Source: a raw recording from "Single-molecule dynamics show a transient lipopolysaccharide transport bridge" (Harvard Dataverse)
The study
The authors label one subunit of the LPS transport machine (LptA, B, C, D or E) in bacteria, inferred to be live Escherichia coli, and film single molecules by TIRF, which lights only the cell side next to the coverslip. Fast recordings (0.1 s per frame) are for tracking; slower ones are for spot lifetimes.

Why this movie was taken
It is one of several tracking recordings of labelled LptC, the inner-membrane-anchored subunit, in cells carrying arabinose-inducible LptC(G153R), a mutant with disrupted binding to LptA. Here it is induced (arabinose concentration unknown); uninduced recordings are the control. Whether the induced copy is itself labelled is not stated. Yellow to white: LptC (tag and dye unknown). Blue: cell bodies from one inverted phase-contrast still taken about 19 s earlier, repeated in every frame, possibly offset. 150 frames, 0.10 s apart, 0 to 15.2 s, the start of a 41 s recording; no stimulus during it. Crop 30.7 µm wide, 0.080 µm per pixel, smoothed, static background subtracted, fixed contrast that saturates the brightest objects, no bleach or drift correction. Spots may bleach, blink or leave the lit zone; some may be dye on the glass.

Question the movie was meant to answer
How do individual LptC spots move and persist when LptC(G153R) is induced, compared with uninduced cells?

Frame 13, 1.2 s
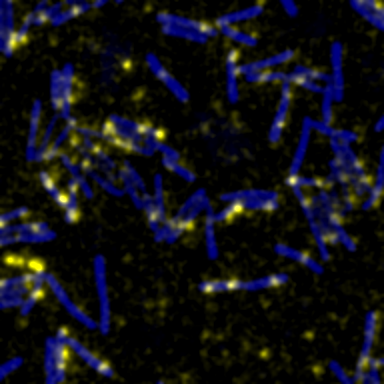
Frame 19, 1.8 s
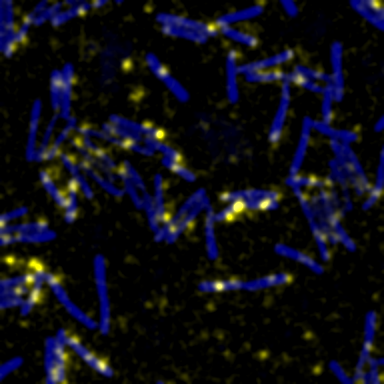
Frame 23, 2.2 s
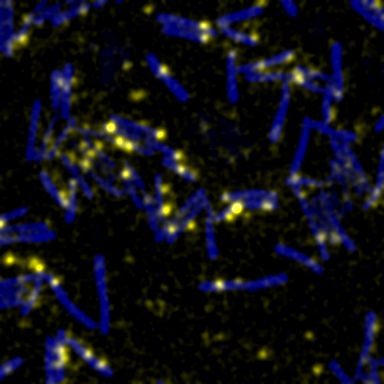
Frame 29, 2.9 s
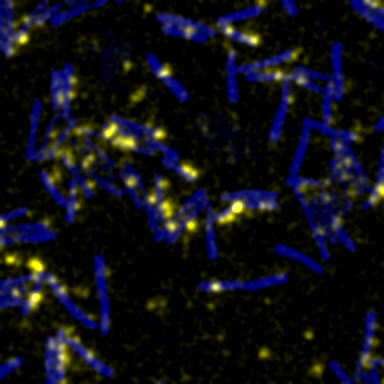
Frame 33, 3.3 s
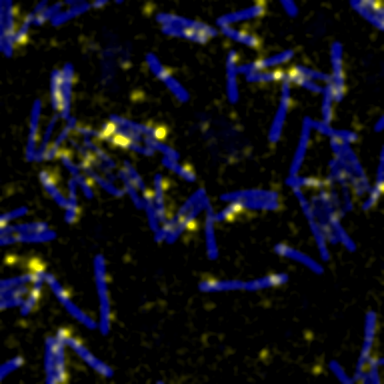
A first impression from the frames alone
Fixed site whose LptC signal rises to saturation and falls again. Seen: in the sampled frames one spot stays within about a pixel or two from 0.8 to about 8.2 s, while its brightness climbs from ordinary to saturated (about 1.7-2.6 s), falls, and climbs again near 6.0 s as neighbouring signal stretches along the adjoining cell. Dye stuck on glass should lose labels in steps and not gain them. Inference: this could be a fixed docking place that recruits and releases several LptC, such as a lasting transport site. A stuck label crossed by mobile LptC would look similar. The notes tested stillness but not stillness combined with reversible gain.

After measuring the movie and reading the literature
Moving molecules probably overlap a spot staying put
One fluorescent spot that seemed to gather and release several transport-protein molecules looks mostly like a steady, motionless emitter that switches off at about 9 seconds while moving neighbours overlap it, although for about 0.7 seconds one extra molecule may really have sat on it.

The needed tests that could not be run come first: unsaturated intensities, counted single-label steps, and an outer-membrane partner imaged at the site. A fourth, comparing two models frame by frame, came out against my reading though it discriminates poorly.

LptC is anchored in the inner membrane and may be held still when part of a bridge. The proposal was that one place gathers and releases several LptC. At the one site examined, what is seen is a motionless spot, A, steady to about 20 nm in 14 quiet frames, present from the first frame and lost at about 9.2 s within 2-3 frames. A second fixed spot lies 0.9 µm away.

A's fitted brightness keeps returning to about 290 and is between 240 and 340 in 73 of 92 frames. With that floor held, 29 of 92 frames need no neighbour; in 54 of the other 63 the nearest extra emitter lies at least 0.24 µm away. Injected co-located emitters were placed within 1.9 px in 16 of 16 trials, and offset ones 4.0-4.8 px away in 8 of 8, so the position readout can tell them apart. The extra also moves, from upper right to left during 1.9-2.8 s. Mobile spots still cross the place after A is lost.

Against this: A exceeds 340 in 16 frames, including all of frames 20-26, and the extra is under 1.5 px away in frames 21 and 23. A model with gain at A fits better in 49 of 63 frames, though it has one more parameter and was also chosen in 4 of 8 offset injections. The flank away from the cell rises too. Later localisations are densest near A and B, though they include duplicates. Fixed spots gained more often than nearby control positions, 165 events in 221 windows against 179 in 1,056, without brightness matching.

Fixed spots with such gains were flagged in 6 of 6 movies, including both uninduced controls, so they are not tied to the mutant. They also occur at 5 of 25 off-cell spots.

The presentation could have produced the impression: clipping, smoothing and two-fold enlargement merge neighbours within about 0.3 µm into one swollen bright spot, and the sampled stills miss the movement between them. The still phase image may be offset, so whether A lies on or beside the cell is undecided.

Overlap is inferred, at about 70%. The identity of the resident, LptC or label on glass, is untested. The source paper could not be opened. The nearest paper opened, PMC5147803, already shows nearly still envelope proteins in E. coli. Nothing firm is left as new.

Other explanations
1. One extra LptC briefly at A, about 0.7 s in frames 20-26, with ordinary overlap otherwise (about 18%). For: amplitude 340+ in 7 of 7 of those frames. Against: clipping hides the core; in frames 25-28 the fitted extra is 1.4-4 px off and moving.
2. Lasting dock recruiting several LptC repeatedly (about 7%). For: gains also at 60-61 and 85-90; localisations after loss are densest near A and B (15 and 14 per grid point, 95th percentile 10), though they contain duplicates; static spots gain more often than nearby controls (165 events in 221 windows against 179 in 1,056), though the controls are not brightness-matched. Against: only 2 of 92 frames place the extra within 1.5 px, and only 7 of 155 later localisations lie within 1.2 px of A.
3. Blinking multi-dye label (about 4%). For: off-cell fixed spots can gain reversibly, 5 of 25 windows, 7 events, none of the 14 in the main movie. Against: the extra is usually off-centre.
4. Focus or lamp change (about 1%). Against: B stays near 240 while A rises in frames 19-29.
Glass label or held LptC as resident: undecided. Off-cell floors are 52-137 in 23 of 25 windows, but 225 and 228 in 2, so A's brightness of 290 decides little.

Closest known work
PMC5147803 (opened in passages) is the nearest paper opened: GFP-TonB and labelled FepA in live E. coli diffuse within confined regions (about 0.27 and 0.18 µm radius), and apparent clusters are seen. Same: single labelled envelope proteins that stay almost in place. Different: other proteins; the passages read do not treat brightness gain at a fixed site. PMC4161238 (not opened; abstract opening only): FliN exchange in the flagellar switch, a known case of subunit turnover in a fixed complex. PMC13742822 (opened, no matching passages): Lpt structures, no live-cell dynamics seen. Nothing is left as new here: the only open remainder is an unproven 0.7 s pause at one site.

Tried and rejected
Single free-Gaussian fits broaden and wander when neighbours overlap. The gain rates of a check are not used as a test, since static spots were selected for brightness; they are reported under rival 2 because they run against my reading. The off-cell count in a check was always zero through a coding error; checks correct it. My earlier statement that off-cell spots were flat was true only in the main movie (0 of 14), not elsewhere (5 of 11). My earlier claim that A was brighter than all steady off-cell spots is narrowed: two have floors of 225-228. Unsaturated intensities, single-label step counts and labelled LptD could not be tested.

